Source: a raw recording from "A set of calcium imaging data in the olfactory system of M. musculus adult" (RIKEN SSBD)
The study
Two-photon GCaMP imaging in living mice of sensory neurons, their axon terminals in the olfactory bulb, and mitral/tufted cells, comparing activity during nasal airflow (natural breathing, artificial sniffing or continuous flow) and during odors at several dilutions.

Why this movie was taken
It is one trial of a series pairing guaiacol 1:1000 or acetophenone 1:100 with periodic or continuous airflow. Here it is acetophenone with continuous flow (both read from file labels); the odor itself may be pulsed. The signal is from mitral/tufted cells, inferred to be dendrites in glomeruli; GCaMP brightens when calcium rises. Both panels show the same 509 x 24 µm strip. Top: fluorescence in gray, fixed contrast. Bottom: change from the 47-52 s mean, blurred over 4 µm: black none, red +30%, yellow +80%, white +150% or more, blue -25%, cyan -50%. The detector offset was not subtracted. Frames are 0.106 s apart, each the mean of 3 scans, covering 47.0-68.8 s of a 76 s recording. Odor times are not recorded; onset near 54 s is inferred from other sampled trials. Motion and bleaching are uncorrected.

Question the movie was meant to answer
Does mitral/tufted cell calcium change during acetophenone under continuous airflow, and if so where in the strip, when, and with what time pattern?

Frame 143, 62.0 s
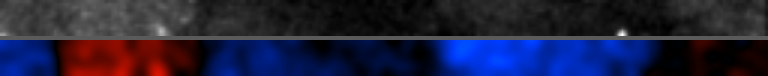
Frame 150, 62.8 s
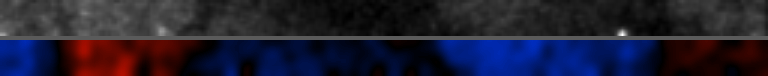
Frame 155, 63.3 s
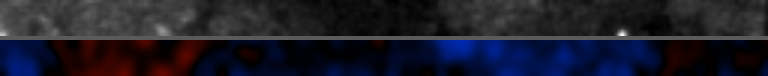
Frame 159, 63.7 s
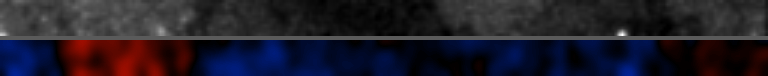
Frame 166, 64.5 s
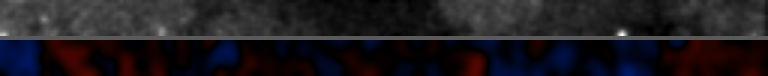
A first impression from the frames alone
One strongly excited glomerulus turns on after the odor while others are at their deepest suppression. From about 61.6 to 62.0 s the large tuft fills to its borders at about +14%, in the same period as the bright territory beyond the gap sinks to its lowest level, about -20%. It then gives irregular bursts for seconds. It was among the stronger odor responders, so neither response size nor uniform dimming predicts this. The notes report the same rise in the other continuous acetophenone trial and the opposite sign after guaiacol. An odor-specific off-response, or release from inhibition by the glomeruli that fall silent, is possible.

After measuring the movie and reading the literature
One glomerulus rebounds after acetophenone, sinks after guaiacol
In one mouse, a patch of output-neuron dendrites that two odors both excite was brighter than before for seconds after acetophenone ended (3 of 3 trials) and dimmer after guaiacol ended (3 of 3 trials); why is untested.

Not tested, and not testable here: blank trials, interleaved odor order, receptor input to this glomerulus, odor timing and breathing. The cause is therefore open.

What is seen is clear. The strip crosses seven territories of presumed mitral/tufted dendrites. The odor drives most of them in pulses until about 60.6 s, and afterwards five of seven sink below their pre-odor level. The large tuft does not. It returns to baseline, then about a second later brightens across its width while the territory beyond the gap is lowest. The rise averages +0.155 over 61.5-63 s, outside the pre-odor range, and remains near +0.1 to the end. The right-hand territory is slightly up too. The bursts are little more than ordinary fluctuation.

The large tuft is up in 3 of 3 acetophenone trials and down in 3 of 3 guaiacol trials, with continuous or periodic airflow. Lateral registration and a later baseline leave all six signs unchanged, and shifting the pre-odor image changes the tuft by at most 4%. Flat gaps argue against bleaching. Two guaiacol trials drift laterally, axial change is not excluded, and file numbering suggests that odors were run in blocks.

The reader's explanations separate. An odor-dependent after-response is supported. Release from inhibition by the territories beyond the gap is contradicted as the sole cause. Their fall and the tuft's rise do coincide in both continuous acetophenone trials. But they are nearly as low in both continuous guaiacol trials, when the tuft falls. The tuft also stays raised after they recover, and in the periodic acetophenone trial while they are strongly active. Unseen glomeruli remain possible. Lingering odor is weakened, not excluded, by the initial return to baseline and by sniff-locking that does not grow.

I had proposed that stronger drive leaves deeper suppression. Acetophenone does drive the tuft less, and the continuous trials fit (Spearman -0.96, n = 7). The periodic pair does not (-0.29), reversing to +0.90 without the two leading territories, and trials of one odor do not follow it. That explanation is withdrawn.

The nearest paper opened, PMC3578271, already reports OFF responses in glomerular regions and neurons whose response type changes with odorant. What may be new is narrow: one territory, excited by both odors, left in opposite states. A published odor afterimage could not be read, nor could the likely source paper, whose Figure 8 or S8 may plot these traces.

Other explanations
The first three compete on cause if the change is real.

1. Release from inhibition by the silent territory E. For: in 2 of 2 continuous acetophenone trials B starts to rise (61.73, 61.84 s) about 0.1 s before E's minimum (61.84, 61.95 s); slow B-E correlation is negative there (-0.33, -0.15). Against: in 2 of 2 continuous guaiacol trials E is also low (-0.38, -0.41, against -0.44 and -0.46 after acetophenone) yet B falls; at 63.5-65 s B stays up after E recovers (E -0.02, -0.04; B +0.22, +0.16) and, in periodic acetophenone, while E is at +0.64; fast B-E correlation is 0.04 and -0.01. Sole cause about 7%. Glomeruli outside the strip: untested, about 20%.

2. Lingering acetophenone or a receptor after-response in B's input. For: odor-specific, lasts seconds. Against: B returns to baseline first; sniff-locking does not grow. Untested without input imaging; about 30%.

3. Rebound or other local circuit effect within B. Fits the delay; untested; about 35%.

4. Session order. Acetophenone files are 105-107, guaiacol 109-112, so odor and block are confounded. Not testable with the files offered; about 8%.

5. Movement or focus. Lateral: continuous guaiacol drifts 2-4 pixels (1.3-2.6 um), but registration leaves the sign and size, and 112 drifts about 1 pixel. Structure correlation of B is lower after guaiacol (0.47-0.77, against 0.74-0.92 after acetophenone), so some axial or activity change is possible. About 4%.

6. Uniform dimming: excluded by opposite signs in adjacent territories.

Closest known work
PMC3578271 (passages opened) is the nearest. Two-photon calcium imaging of juxtaglomerular neurons and glomerular regions in mouse: 2% of 91 responding glomerular regions had OFF and 11% INHIBITED responses, and some individual neurons changed response type between two odorants. Same: OFF signals at glomerular scale, and response type that depends on odorant. Differs: here one M/T dendritic territory is excited by both odors and differs only afterwards.

PMC4219419 (passages opened): mitral cells occasionally show off-responses; none in almost 1000 external tufted cell-odor pairs. Differs: single cells.

PMC3610170 (passages opened): M/T glomeruli; odor offset can seem to evoke responses through sniff bursts. Differs: here nasal airflow is artificial, so this is less likely.

PMC6397952 (one passage opened): M/T cells selective for concentration decrements. Differs: single-sniff time scale, spikes.

PMC3761593, Patterson, Lagier and Carleton 2013 (could not be opened; title seen): says representations 'persist as an odor afterimage'. Possibly closer; unverified.

Left as possibly new: opposite after-states of one glomerulus following two odors that both excite it, counted in one territory (B), with a weak second (G).

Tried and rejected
Release by E as sole cause: contradicted by 2 of 2 continuous guaiacol trials and by periodic acetophenone.
Stronger drive gives deeper after-suppression: offered in the first version, now dropped; the periodic pair does not show it, it reverses there without B and G, and it fails between trials of one odor.
Lateral movement: small in acetophenone; the same measure detects 2-4 pixels in 109 and 110, so it can see movement; registered values keep their sign.
Choice of baseline: 52-54.4 s gives +0.166, +0.228, +0.197 and -0.278, -0.283, -0.327.
Bright spot in B: the interior without it still rises. The spot itself is up after both odors (a check map) and was excluded.
Special bursting: only slightly above pre-odor fluctuation.
2 SD onset test: uninformative in periodic trials, where sniffing inflates the threshold; 107 has no sustained crossing.

